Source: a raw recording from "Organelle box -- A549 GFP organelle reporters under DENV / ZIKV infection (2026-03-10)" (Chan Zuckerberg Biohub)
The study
Live human lung adenocarcinoma A549 cells, each well carrying one GFP-tagged organelle marker, are imaged in 3D on a spinning-disk confocal in two uninfected wells, a Dengue-infected well and a Zika-infected well. The collection allows organelle and cell appearance to be compared across conditions over time.

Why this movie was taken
It is one of 16 fields of the NPM1 marker from the Zika well (D1); fields of a well may overlap and are not independent replicates. Left panel: GFP-tagged NPM1, a nucleolus marker, as a maximum projection that may not span the whole cell depth (gamma 0.7, fixed contrast; the brightest parts can saturate). Right panel: label-free phase of the same field, one plane. No channel reports which cells are infected. There are four frames, at 0, 6, 12 and 18 h after the first frame; filming began a few hours after virus was added, and the dose is not given. Scale 0.353 µm per pixel. Cells can move, divide or detach unseen between frames. Bleaching, drift and focus are uncorrected. The field was not chosen for what it shows and may be uneventful.

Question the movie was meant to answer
In a well given Zika virus, do the NPM1-GFP signal, the nuclei, and the shape and number of cells change over 18 h, and if so, how?

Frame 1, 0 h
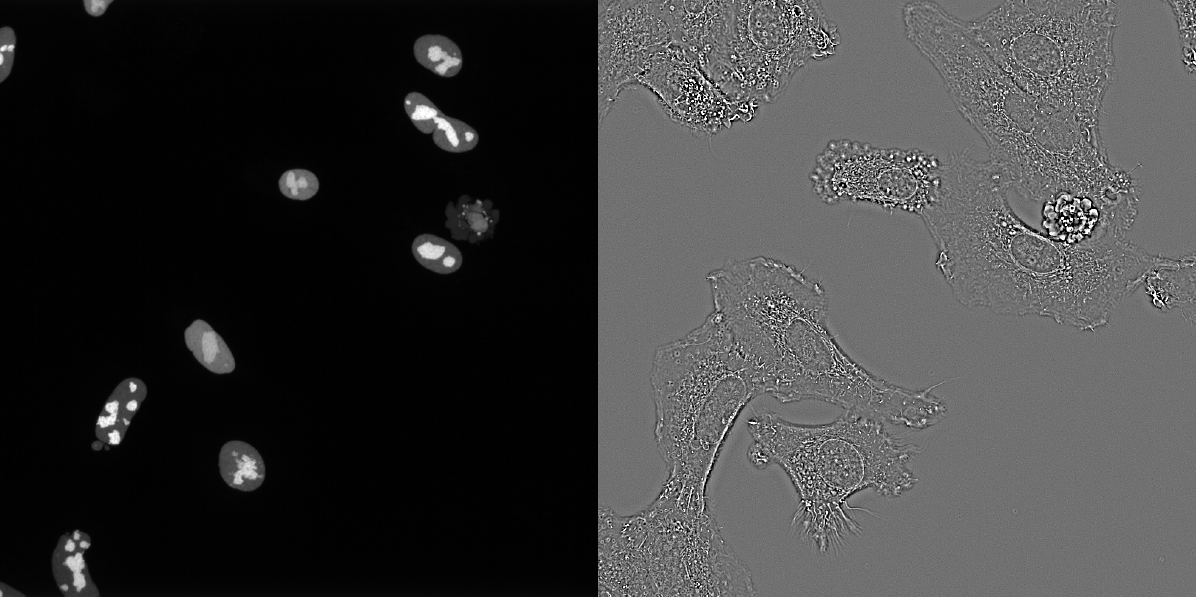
NPM1 is an abundant nucleolar protein that helps form the granular component, the liquid-like outer region where ribosomal subunits mature. It exchanges continually with the nucleoplasm, so NPM1-GFP normally marks dense nucleoli within a dimmer nucleus, and stress or death can redistribute it. Zika replicates on ER membranes in the cytoplasm, but its capsid can reach the nucleolus: in infected rodent neural progenitors, nucleolar NPM1 fell by about 40% relative to the nucleoplasm (PMC5709411). The movie probes this, but cannot show which cells are infected.

Most cells look viable: they are flat and spread, with thin lamellae and, in one, retraction fibres, and their nuclei hold one to several irregular, sharply bounded nucleoli, usually about four to six times brighter than the nucleoplasm. Three nuclei differ, with a ratio near two: a large one, a smaller one in a contracted cell with a blebbed margin, and one cut by the upper edge. Such nuclei also occur in the uninfected wells, so the pattern is not in itself a sign of infection. One nucleus is pinched into two lobes, its nucleolus running into the neck, although overlapping sisters are possible. Another has small NPM1-containing bodies beside it, probably micronuclei. At least one nucleus at the upper edge carries no detectable NPM1-GFP.

One cell is already dying: it has rounded into a cluster of blebs, and dim NPM1 fills them around a condensed remnant, so nuclear confinement has failed. This resembles apoptosis, but uninfected A549 wells lose cells this way too, so the cause is open.

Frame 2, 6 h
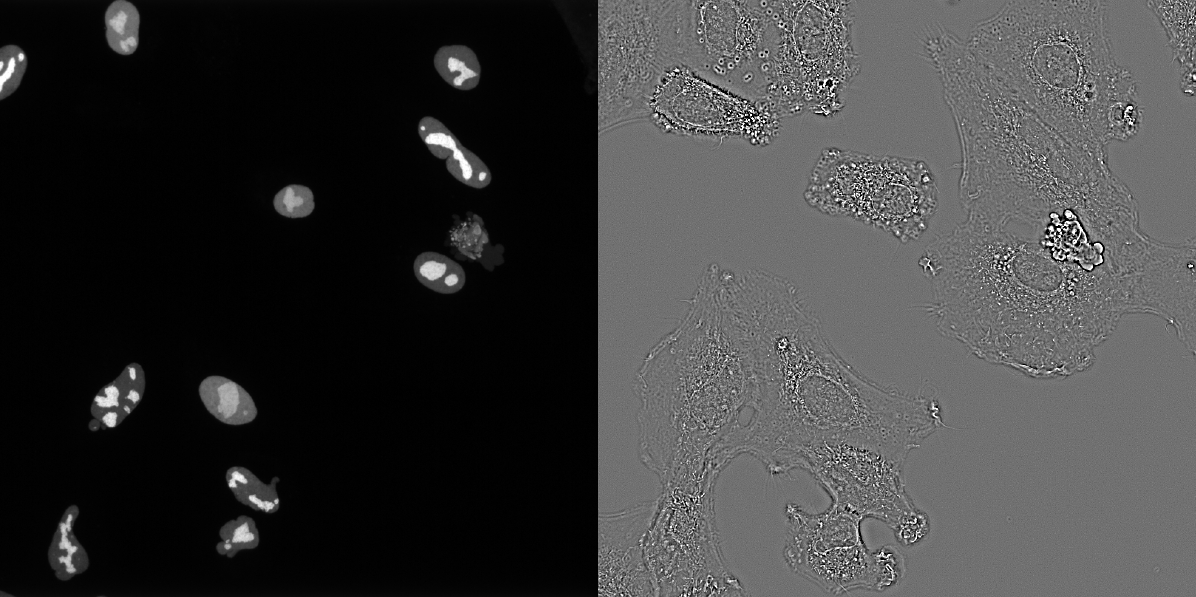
The cell with retraction fibres has probably divided: its single nucleus is replaced by two smaller ones in two cells still close together. Mitosis itself fell between frames. In other cells NPM1 disperses at mitosis and returns as nucleoli re-form; both presumed daughters already have bright nucleoli, so they are back in interphase. Their nuclei are misshapen, one lobed and one with a thin projection, perhaps from imperfect chromosome segregation. At the upper right edge, a cell mostly out of view shows faint NPM1 throughout its visible cytoplasm where none was seen at 0 h, as would happen in mitosis, though early loss of nuclear confinement is also possible.

The dying cell has broken down further, its NPM1 scattered into small fragments beside a dim bleb, while the neighbouring nucleus stays intact. The contracted cell survives, and all three low-contrast nuclei keep a ratio near two, so the pattern is not a rapid prelude to death. The bilobed nucleus still has nucleolar NPM1 running through its neck, which favours one constricted nucleus.

Cells at the upper edge show more round vesicles, possibly vacuoles. Zika can induce vacuolation, but other stress can too. NPM1 shows no field-wide loss from nucleoli.

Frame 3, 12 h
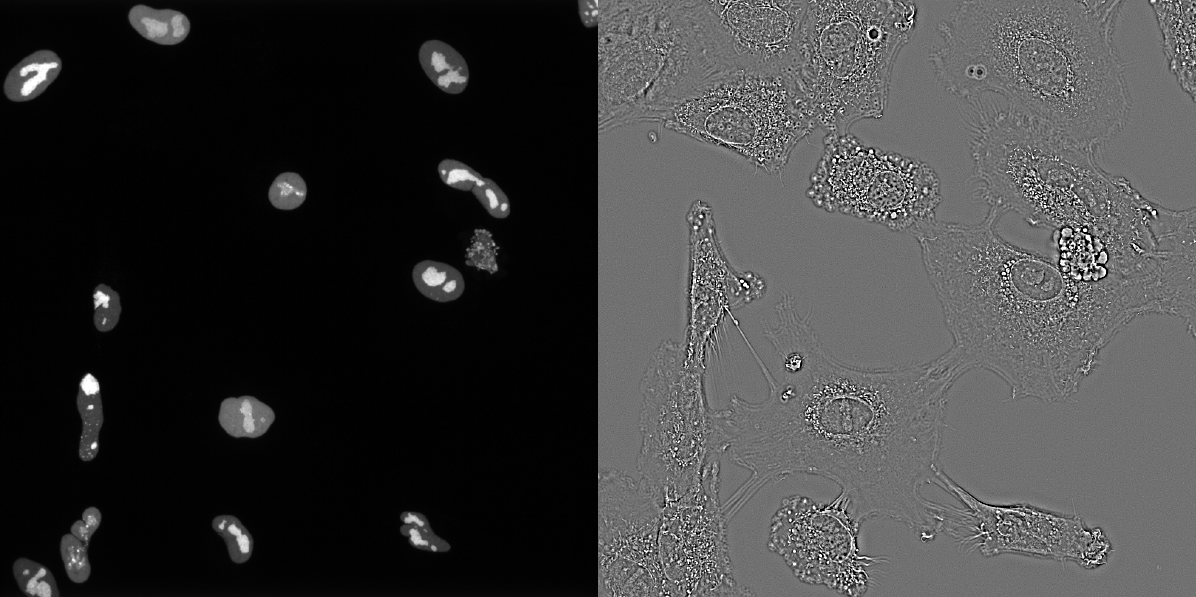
NPM1 has moved outward in one cell at lower left. Where a nucleus with dense nucleoli lay, there is now a larger body with two touching lobes, its nucleoli reduced to fine clumps and its nucleoplasm brighter: the ratio has fallen from about five to two while total NPM1 is unchanged. This is redistribution rather than loss, as expected in severe nucleolar stress or early nuclear breakdown, although nucleoli re-forming after mitosis could look similar.

Above it, the micronucleated nucleus has probably been replaced by two unequal ones, a small nucleus and an elongated one, whose combined NPM1 is close to the original. No mitosis was caught, and movement could also explain this. The elongated nucleus keeps one very dense nucleolus plus many fine NPM1 specks, perhaps prenucleolar bodies or nucleolar stress. The presumed daughters seen earlier have moved apart and stay NPM1-bright.

The contracted cell's nucleolus has broken into small bright granules and covers less of the nucleus, a sign of altered nucleolar organisation. The other two low-contrast nuclei persist. The flat upper-right nucleus has broadened and its nucleoli are dimmer, but its nucleoplasm has not brightened and total NPM1 is unchanged, so flattening explains this better than outward movement.

The bilobed nucleus has a tighter neck, with its nucleolus now split but one part still reaching into the neck. The upper cells' vesicles are less evident, which weakens progressive vacuolation. The dead cell persists as blebs with faint NPM1 fragments.

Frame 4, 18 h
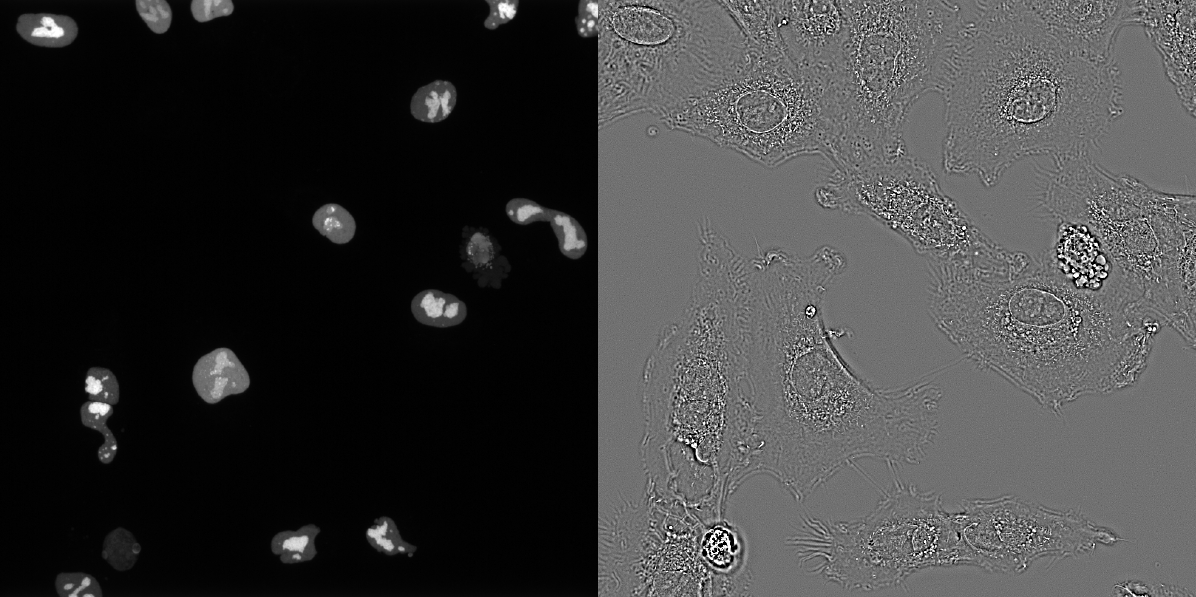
Over 18 h this field shows changes in individual cells, with no shared NPM1 response: most nuclei keep dense nucleoli. At lower left the nucleus that had released NPM1 into its nucleoplasm is gone. A rounded cell about 14 µm across now lies beside its place, with dim, diffuse NPM1, small ring-like blebs and coarse granular contents. It is probably the same cell, now dead: it is much smaller than a mitotic A549 cell, and its NPM1 signal is only a small fraction of what that nucleus held, though part of a rounded cell may lie outside the imaged depth.

The contracted cell has lost most of its blebs and spread into an elongated shape, so that contraction was reversible, but its nucleolus is still broken into granules. Two low-contrast nuclei lie at the upper edge where one was before, so that cell has probably divided and passed the pattern to both daughters. The large low-contrast nucleus has grown broader at the same ratio.

The bilobed nucleus has stretched into two lobes joined by a thin NPM1-containing bridge, probably through mechanical pulling on a constricted nucleus or unseparated sisters. On the left, a nucleus with a dense nucleolus abuts another whose speckled end is drawn into a curved tail; they are probably the small and elongated nuclei brought together, though division of the elongated one is possible. The presumed daughters have come closer again, their nuclei still misshapen.

The dead cell's blebs persist. Cells crossing the field edges make counts unreliable, and nothing here can be attributed specifically to Zika.

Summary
NPM1 concentrates in the nucleolus, a condensate where ribosomal subunits mature, and exchanges with the nucleoplasm. Its pattern therefore reports nucleolar organisation and nuclear integrity. At 0 h most cells were spread with dense nucleoli, three nuclei had low nucleolar contrast, and one blebbed cell was dying, its NPM1 no longer confined to a nucleus. By 6 h one cell had probably divided into two cells with bright nucleoli and misshapen nuclei. By 12 h a lower-left nucleus had become lobed and released NPM1 from its nucleoli into the nucleoplasm, without losing total signal; by 18 h it was gone and a small rounded cell with dim, diffuse NPM1 lay beside its place, probably the same cell, dead. The contracted cell spread again by 18 h, but its nucleolus had broken into granules from 12 h. A micronucleated nucleus gave way to two unequal ones, and an upper low-contrast nucleus to two, both probably by division. A bilobed nucleus stretched into two lobes joined by a thin bridge. Division, movement, death and recovery thus occurred cell by cell, while most nucleoli persisted.

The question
Partly answered. NPM1 showed no field-wide loss or redistribution: most nuclei kept dense nucleoli at all four times. Three nuclei already had low contrast at 0 h, and similar nuclei occur in uninfected fields, so this class is not evidence of infection. Two cells did change their NPM1: one released it before probable death, and one had its nucleolus fragment while the cell survived. Nuclear shape became more irregular: 4 of 9 nuclear outlines fully in view at 18 h were clearly indented or lobed (touching nuclei count as one), against 7 of 51 in three uninfected fields. Two other Zika fields gave 11 of 22 and 2 of 9, so a link is suggestive but rests on one well. Cell shape changed through spreading and migration without shared rounding. NPM1-positive nuclei in view, including those cut by the edge, rose from 11 at 0 and 6 h to about 14 and 15, by probable division and entry at the edges; some cells carry no detectable NPM1-GFP and are missed. One death was evident from 0 h and a second is probable at 18 h; blebbed dying cells also occur in an uninfected well. Without an infection marker, no change can be attributed to Zika.

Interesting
1. The presumed daughters kept lobed or tailed nuclei from 6 to 18 h. This could reflect faulty chromosome segregation or later deformation. I am fairly sure of the shapes, unsure of the cause. Film every few minutes with a histone marker, stain the lamina and viral antigen, and compare nuclear shape with uninfected wells.

2. The large low-contrast nucleus grew by about a third in projected area and about 40% in total NPM1 over 18 h, while its nucleolus-to-nucleoplasm ratio stayed near two. The upper low-contrast nucleus was replaced by two of the same kind. This looks like an inherited state of growing, dividing cells, perhaps a different level of the tagged protein or weaker nucleolar retention, but that is a guess. Measure tagged and untagged NPM1, DNA content and nascent rRNA in sorted cells, with viral antigen staining.

3. The bilobed nucleus kept NPM1 in its neck at 0 and 6 h, had its nucleolus split by 12 h, and was joined only by a thin bridge at 18 h. Cell traction on one constricted nucleus is plausible, as is a persistent link between sisters. I am moderately confident the lobes are connected. Full-depth DNA and lamin imaging, photobleaching one lobe, and myosin inhibition would distinguish these.

